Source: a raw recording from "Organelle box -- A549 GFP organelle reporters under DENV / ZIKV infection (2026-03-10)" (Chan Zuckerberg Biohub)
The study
Live A549 human lung adenocarcinoma cells, each well carrying one GFP-tagged organelle marker (NPM1, H2BC21, ACTB, SLC3A2 or G3BP1), were imaged in 3D every 6 h under four conditions: two uninfected replicate wells, dengue virus and Zika virus. The collection allows organelle markers and cell appearance to be compared with and without infection.

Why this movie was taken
It is one field of uninfected control well A4, one of 31 uninfected fields with this marker; nobody chose it for what it shows. Left: GFP-tagged SLC3A2, a plasma membrane marker, as the archive's maximum projection (may not span the whole cell depth), gamma 0.7, fixed contrast, brightest parts can saturate. Right: label-free phase reconstructed from brightfield, one plane. Spinning-disk confocal, 0.353 µm per pixel. Four frames, at 0, 6, 12 and 18 h after the first; no virus in this well. Cells can move, divide or detach unseen between frames. No correction for bleaching, drift or focus. Fields of one well may overlap and are not independent replicates.

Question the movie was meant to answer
Without virus, what do the SLC3A2 signal and the shape, number and arrangement of the cells look like over 18 h, as a baseline for the infected wells?

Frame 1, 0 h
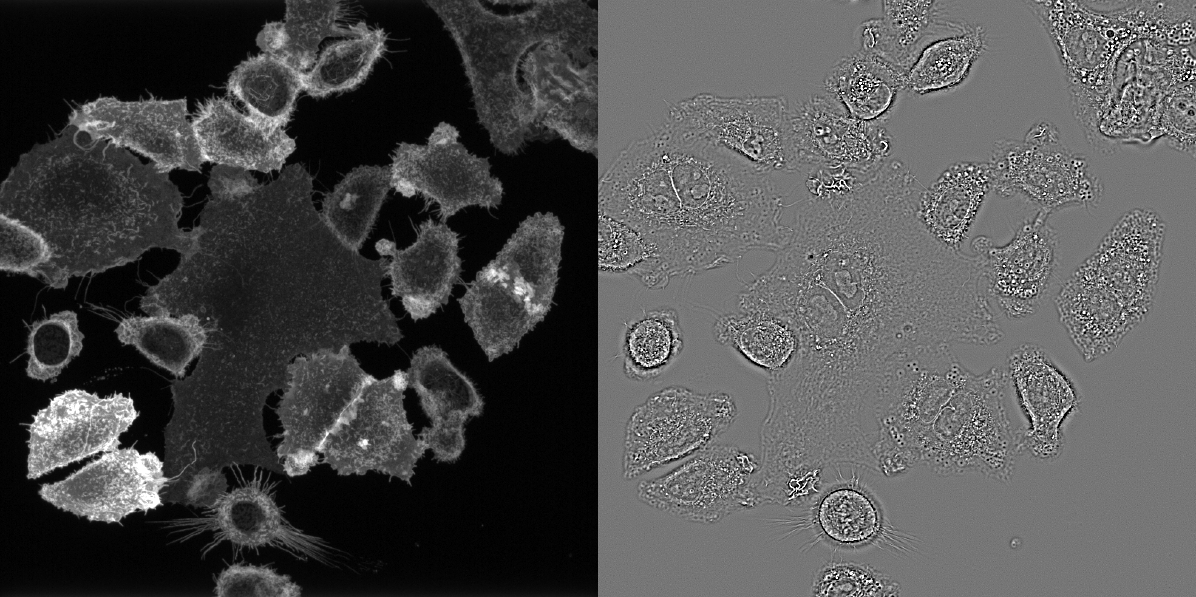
These are A549 lung adenocarcinoma cells growing as a sparse, adherent layer without virus, covering a little over half of the field. SLC3A2 (CD98 heavy chain) is a single-pass glycoprotein that pairs with light chains such as LAT1 and xCT, bringing these amino acid transporters to the plasma membrane; in other work it also associates with β1 integrin, linking nutrient uptake to adhesion [PMC10562705]. Its GFP tag therefore outlines the cell surface, and the series will show how far surface signal, shape and cell number drift over 18 h without infection.

At the start the cells look adherent and intact but heterogeneous. SLC3A2 marks edges, filopodia and short surface threads that are probably microvilli or folds, and is stronger along a cell-cell contact, where two membranes meet. In the compact cells a dark interior can fill nearly the whole rounded body, so it is not simply the nucleus; the roof of these tall cells probably lies above the projected range. Two adjacent cells are far brighter than the rest, perhaps high-expressing sisters. Two huge flattened cells are dim, through low expression or because thin, smooth membrane adds little signal to the projection; phase shows two closely apposed nuclear profiles in each, suggesting binucleation or two tightly joined sisters. One rounded cell keeps long radial fibres, probably retraction fibres left as it pulled in; it may be nearing mitosis or simply less spread. Dotted trails on bare substrate may be membrane left by moving cells.

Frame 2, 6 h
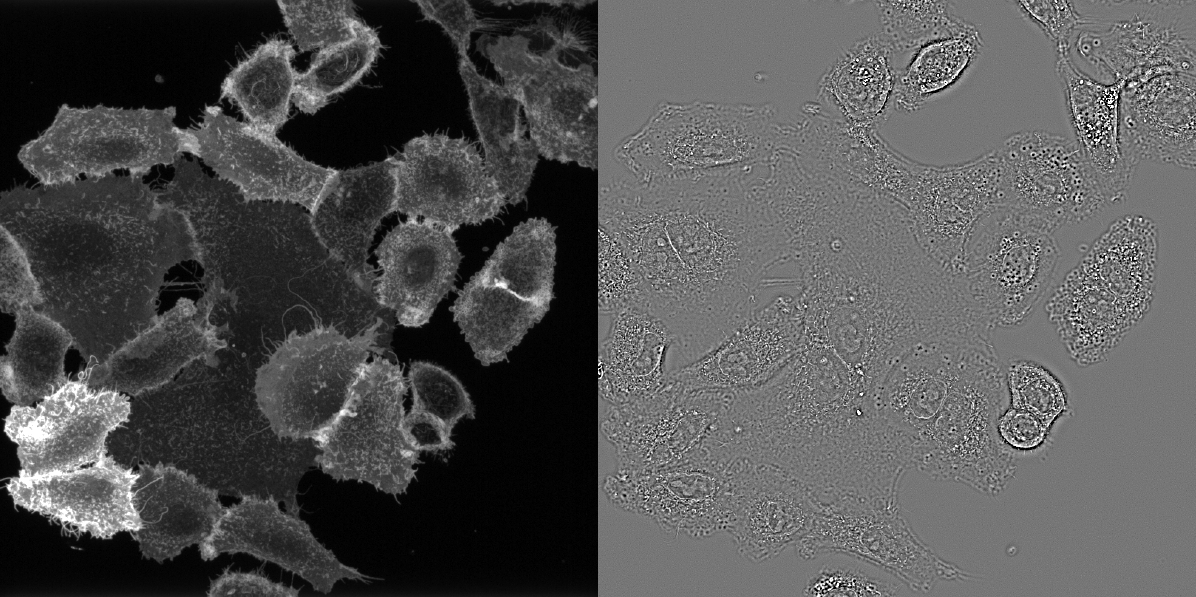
The uninfected cells are spreading and drawing together, so that cell cover rises from about 57 to 66% of the field and scattered cells become a more connected group. The two giant dim cells, joined at 0 h by one narrow bridge, now meet along a broad front, and one has also spread against the upper bright cell. Neighbours along their upper margin have joined into a chain. Probably actin-driven lamellipodia extend until they meet other cells.

Cells are probably dividing too. The rounded cell with radial fibres is gone, and two well-spread, similarly labelled cells lie near its place. This favours the mitotic reading, with daughters respreading, but respreading plus arrival of another cell remains possible. Beside the paired cells at the right, a tall cell with one visible nuclear profile and a thin lobe has been replaced by two rounded cells pressed together, each with a nucleus, most simply a second division. The small compact cells at the left have probably flattened, since broader cells now occupy their places.

In the elongated body at the right, bright SLC3A2 patches have given way to a sharp transverse line, probably overlapping ruffles or folds settling into one contact between two cells. The bright pair stays far brighter than its neighbours and adjacent, while both its cells grow conspicuous curled protrusions. Differences in expression thus persist as shapes change: substantial motility belongs in this virus-free baseline.

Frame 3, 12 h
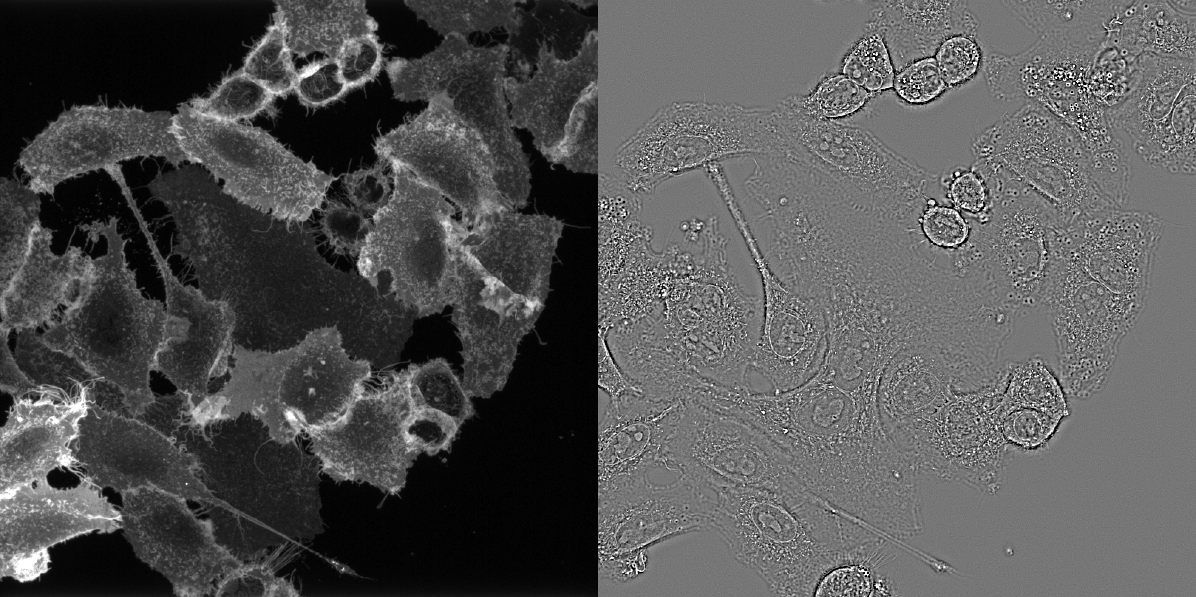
The uninfected cells are still dividing while they migrate. Near the upper edge, two compact cells have been replaced by a chain of four small rounded ones, most simply two divisions with daughters not yet respread. Another small round pair sits where a dim spread cell lay; its similarly weak SLC3A2 label suggests daughters, although the blebs in phase leave early death possible. At the lower edge a cell has rounded up on short radial fibres, perhaps entering mitosis.

Motility is also stretching cells. At the lower edge, one body lies well back from a thin process some 65 µm long whose tip is near the earlier cell's tip, probably a trailing tail whose adhesions release slowly. Another cell is joined to its upper neighbour by a strand about 50 µm long. No separate cell body lay at the strand's far end at 6 h, so it could be a protrusion, a tail drawn out unseen or a late bridge.

The bright pair has flattened and partly separated, and its mean signal has fallen by about a seventh, probably because its membrane has fewer folds stacked in the projection, though lower expression could contribute. Field-wide bleaching is unlikely, because the other cells do not dim. One giant dim cell, still with two nuclear profiles, has withdrawn its upper margin, exposing bare substrate dotted with SLC3A2-positive remnants; these fit membrane torn off or left at old adhesions. In the other, a bright neighbour spreads a smooth lamella across the sheet, and the two nuclei lie about 20 µm apart, beginning to look like those of two cells.

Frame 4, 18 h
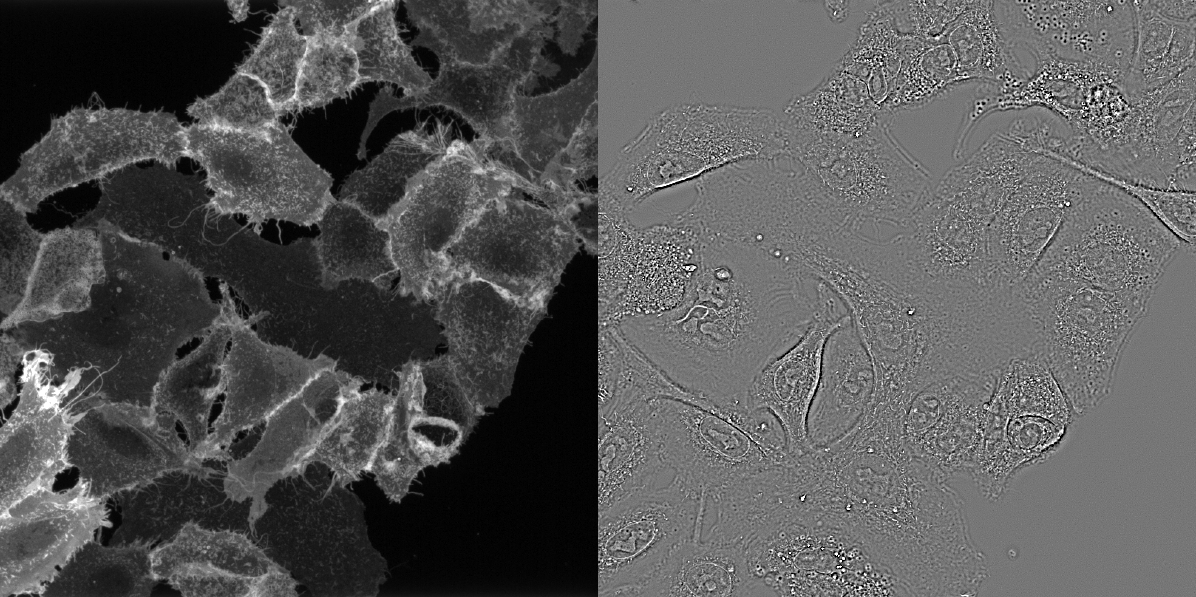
The daughters are respreading and rejoining their neighbours, so the uninfected layer is becoming more continuous and covers about 78% of the field. The four small rounded cells at the upper edge have flattened into a cohesive group, with bright SLC3A2 lines where their membranes meet. Two similarly dim, polygonal cells now lie near the place of the blebbing pair, which strongly favours completed division over early death. The rounded cell at the lower edge has probably flattened too; a bright line crosses the cells there, but the field edge hides whether it divided.

Both earlier strands are gone, fitting tail release and retraction, though a late bridge could also have broken. Motility continues: a new curved tail trails from a cell at upper right, and a cell at the right edge is drawn out into a new process nearly 50 µm long. A fan of fibres lies at the far end of that process, probably retraction fibres where its tail is still anchored.

The giant cell that had withdrawn has spread again, and the other sheet extends over much of the remaining bare ground. That sheet's apparent two nuclei now lie about 50 µm apart, in two equally dim flat areas with brighter cells between them. They are therefore probably two cells, although a stretched link hidden under the neighbours is possible. The lower-left bright cells remain bright and ruffled. Division, changing contacts and marked variation in SLC3A2 signal between cells therefore belong to this field's virus-free baseline.

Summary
SLC3A2 carries amino acid transporters to the surface of these A549 cells. Its GFP tag therefore follows their membrane as uninfected cells spread, migrate and divide.

At 0 h the cells are scattered and vary widely in label. They include a very bright pair, two huge flat dim sheets and one rounded cell held by radial fibres. By 6 h that cell is gone and two spread cells lie near its place, probably its daughters; a lobed cell has become two rounded ones, and neighbours have joined into chains. By 12 h two compact upper cells have become four small round ones, and a dim cell has become a round pair. A giant cell has also withdrawn, leaving dotted membrane behind, and two long strands stretch between or behind cells. By 18 h the upper group and the dim pair have flattened, with SLC3A2 lines marking contacts. The earlier strands are gone, but another cell has drawn out a new process.

Adhesion, rounding and respreading thus remodel the layer repeatedly. Its giant dim cells survive and its bright cells stay relatively bright.

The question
The movie answers partly. Without virus, SLC3A2 stays mainly at cell edges, surface threads, protrusions and contacts in all four frames, with large differences between cells. Shapes range from flat sheets to elongated, ruffled and rounded cells. Cover rises from about 57% (0 h) to 66, 70 and 78% (18 h), and scattered cells become a more connected but still gapped group. Number probably rises through about five divisions, two by 6 h and three by 12 h; respreading at 18 h supports the later three. More may be hidden. The typical signal of the cell layer does not fall, so field-wide bleaching is not evident. No clear death is seen.

Six-hour gaps hide mitoses, and cells cross the field edges, so neither growth rate nor lineages are secure. Dimming of the bright pair cannot be divided between flattening and lower expression, because parts saturate and cells leave the field. One field cannot define the range of the baseline, but two other uninfected fields also fill in steadily, from 58 to 81% in this well and 44 to 70% in the replicate well. No infected well is shown here for comparison.

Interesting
1. The lobed cell that became two rounded cells by 6 h leaves them pressed together at 12 h, and by 18 h a bright SLC3A2 ring surrounds one. They are probably sisters. This could be entosis, one living cell entering another, or simply overlap; in other epithelial lines mitotic rounding can drive entosis [PMC5505699]. Confidence is low. Full z-stacks, faster imaging, a LAMP1 marker and ROCK inhibition would test it.

2. Two huge dim sheets each show paired nuclei in phase at 0 h, without an SLC3A2 line between them. One keeps its pair close and is a good candidate for a binucleate cell after failed cytokinesis. In the other the apparent pair moves from about 13 to 50 µm apart and ends in two flat areas, so it was probably two closely joined cells, or else a binucleate cell being stretched or split. Low signal may reflect thin, smooth membrane rather than low expression. DNA staining, lineage imaging and cell-integrated SLC3A2 intensity would separate these ideas.

3. SLC3A2-positive dotted trails lie on bare substrate at 0 h, and dots cover the ground a giant cell vacated between 6 and 12 h. Moving cells may leave transporter-bearing membrane behind, possibly as retraction fibres with migrasomes, which in other cells grow on such fibres [PMC5674152]. Shedding is well supported; migrasome identity is uncertain. Minute-scale imaging with TSPAN4 and integrin markers would test it.

